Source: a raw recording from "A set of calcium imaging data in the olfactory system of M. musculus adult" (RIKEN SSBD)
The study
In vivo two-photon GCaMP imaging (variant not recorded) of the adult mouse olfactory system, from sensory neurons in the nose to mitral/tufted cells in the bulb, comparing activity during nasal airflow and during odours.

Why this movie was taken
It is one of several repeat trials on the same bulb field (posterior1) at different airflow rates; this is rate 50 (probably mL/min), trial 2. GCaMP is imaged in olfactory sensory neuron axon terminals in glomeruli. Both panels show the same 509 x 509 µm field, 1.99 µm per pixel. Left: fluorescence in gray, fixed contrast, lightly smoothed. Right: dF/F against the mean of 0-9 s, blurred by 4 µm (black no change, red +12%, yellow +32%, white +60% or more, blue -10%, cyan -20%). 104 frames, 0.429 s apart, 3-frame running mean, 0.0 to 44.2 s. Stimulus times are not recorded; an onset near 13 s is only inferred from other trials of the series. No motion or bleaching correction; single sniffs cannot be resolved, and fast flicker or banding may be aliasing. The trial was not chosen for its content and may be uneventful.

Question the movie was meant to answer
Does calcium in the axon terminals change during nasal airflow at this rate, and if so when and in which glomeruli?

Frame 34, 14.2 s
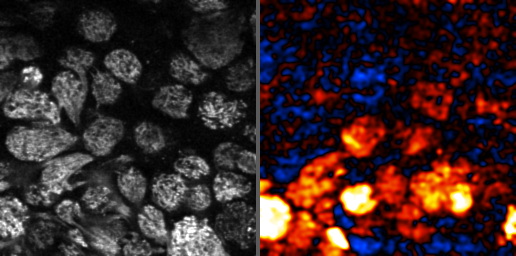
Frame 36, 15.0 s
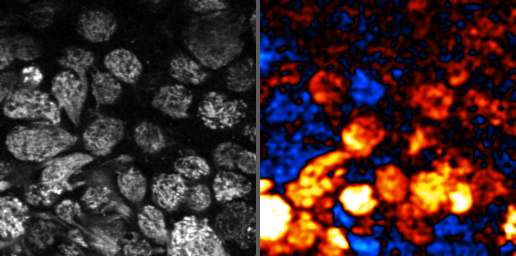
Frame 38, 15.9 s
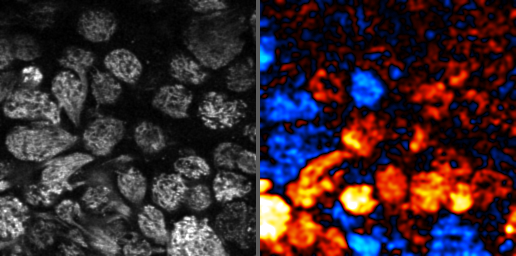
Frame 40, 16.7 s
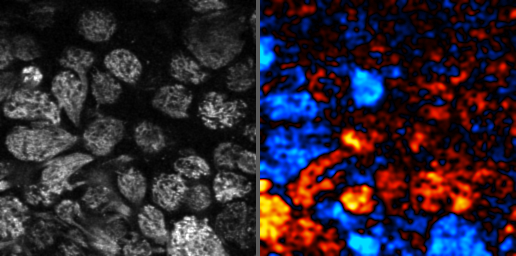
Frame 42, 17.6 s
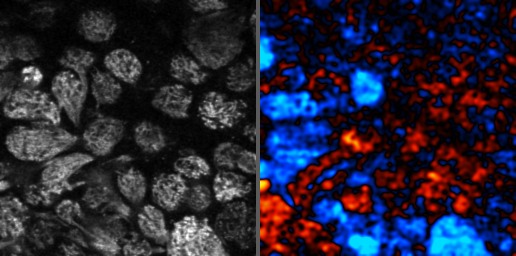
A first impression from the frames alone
Excitation is brief but suppression is sustained, in axon terminals of the same field. Seen: the rises peak around 14-15 s and are nearly gone by 19-20 s. Filled-outline losses of roughly 10-20% hold until about 23-24 s and then lift. Trials at stronger flow, as given in the notes, keep the excited axons loaded until about 23.5 s, so the stimulus probably continued after excitation ended here. Inference: at weak flow, sensory axons may signal onset through excitation and the continued presence of flow through reduced presynaptic calcium. Lost tonic firing (cleared ambient odour or altered breathing drive) and slow presynaptic inhibition both remain possible.

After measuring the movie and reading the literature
Weak airflow: brief excitation, longer calcium drop
In one imaged patch of one mouse's smell centre, weak air through the nose lit up some nerve endings for about two seconds, while a few others dimmed and stayed dim for about ten seconds, which is probably as long as the air kept flowing.

Not tested: no flow log, breathing record, no-flow trial or drug test exists here, so the cause is inferred. All movies show one field, presumably one mouse.

Air was passed through a mouse's nose while calcium was imaged in sensory axon endings of olfactory bulb glomeruli. The first reader saw a brief rise in some glomeruli and a lasting loss in others. The pixels confirm this, in part of the field. Of 45 segmented regions, 16 rise in all four weak-flow trials and 11 of these are near or below baseline at 19-23 s. Six regions, perhaps five glomeruli, stay more than 8% below baseline in all four trials without rising first; none does in a control window. The six do not depend on the reference used.

In the main movie the strongest rises peak at 14.2-14.6 s and are largely gone by 20 s. The teardrop's neighbour, bright bottom and upper large left glomeruli lose 26, 16 and 17% and keep 86-94% of it at 19-23 s. The loss keeps its fine texture, stops near the outline and survives registration. A three-frame mean cannot create an eight-second plateau. Three other suppressed glomeruli mostly begin recovering by 17-22 s, and some never fully recover.

Was air still flowing? At rate 200, 15 of 16 excited regions stay raised at 19-23 s, and four measured ones drop at about 24 s. The clearest suppressed glomerulus starts recovering at 24.0-24.5 s at rate 50, and at 25.3-25.7 s at rates 100 and 200. That suggests equal ten-second flows. A fitted knee is earlier, 21.8-23.9 s, so the match is good only to about two seconds. An onset puff could still explain the brief excitation.

Mechanism is open. Loss that outlives excitation argues against inhibition driven by active neighbours and fits reduced tonic firing. But two glomeruli relax at rate 50 and hold at 200, as lateral inhibition or a graded flow effect would predict. I had also claimed that the main loss barely depends on flow rate; it fails, because with other references it deepens at rate 200.

The timing is therefore compatible with onset by excitation and continuation by suppression, at weak flow and in a few glomeruli; use as a code is untested. The nearest paper opened shows airflow-dependent basal glomerular calcium (PMC13116878); left as new is the seconds-long drop in sensory terminals during a flow step. The likely source paper and key airflow papers could not be read, so it may already be published.

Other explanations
1. Presynaptic (for example GABA-B) inhibition driven by active glomeruli: about 25-30%. Against: S1, S2 and S3 keep 86-97% of their loss at 19-23 s at rate 50, when excitation is near zero. For: S4 and S5 keep only 21-80% then, but 93-95% at rate 200, where excitation lasts; they deepen from about -5 to -18% and -14 to -33%, and S7 likewise holds only at 200. S1-S3 also deepen at 200 (below). Graded direct flow effects predict the same. No blocker test exists.
2. Brief stimulus followed by slow centrifugal or persistent inhibition: about 10%. Disfavoured by recovery near the offset seen at higher rates.
3. The rate-50 excitation is a valve or residual-odour puff at onset: about 15%, not excluded; compatible with continued flow.
4. Motion, focus, bleaching, halo: under 5%.
5. Haemodynamic absorption: about 5%; the loss steps at the glomerular outline, but there is no vascular or calcium-insensitive channel.
6. Slow indicator decay: under 5%.
7. Projection, averaging or display: very unlikely. Single plane, no projection; the 3-frame running mean smears about 1.3 s and cannot make an 8 s plateau. The 0-9 s baseline plus field drift can shift late values by 5-10%, but the six regions persist with no reference and with three others. Gamma was inverted; detector offset was not subtracted and could scale dF/F.

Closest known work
NEAREST OPENED: PMC13116878. Awake mice have stable glomerulus-specific basal calcium, lowered by nasal TTX and nostril plugging and only slightly affected by ambient odour; it cites airflow responses of sensory axons in about 50% of glomeruli. Same: tonic, airflow-dependent glomerular calcium. Differs: mixed cell labelling, manipulations over minutes or more, no flow step. Left as new: a seconds-long drop in labelled sensory terminals during a flow step, with brief excitation in neighbours.
PMC7335155 (opened): GCaMP3 in the same axons, inhibitory responses noted more easily in glomeruli than cell bodies. Differs: odours; it states that GABA-B reduction is largely intraglomerular, which weakens rival 1.
PMC12506969 (opened): airflow discrimination and interneuron imaging; no axon-terminal suppression in the passages read.
PMC9354957 (opened): epithelial imaging method; nothing on flow suppression in the passages read.
Not readable, and any could contain the result: Iwata 2017, Inagaki 2020 ('Widespread inhibition...'), Wu 2017, Connelly 2015, Grosmaitre 2007.

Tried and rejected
RATE-INDEPENDENT LOSS: rejected on re-check. S1 goes from -25% (rate 50) to -28% (200) with N1+N2, but from -27 to -34% with N3 and -25 to -33% with the field median; S2 and S3 deepen by about 40% or more even with N1+N2. One trial at each higher rate.
Also rejected: uniform sustained suppression (S4, S5, S7 recover early at rate 50); drift, motion or focus as the main cause; brightest glomeruli only (brightness against change r = -0.35, and dim S1 is deepest). S6 dips at rate 50 but not clearly at 200 (+3% or -4%, by reference), opposite to the others. Knee fits were unstable for S3-S5, so threshold crossings are given too.

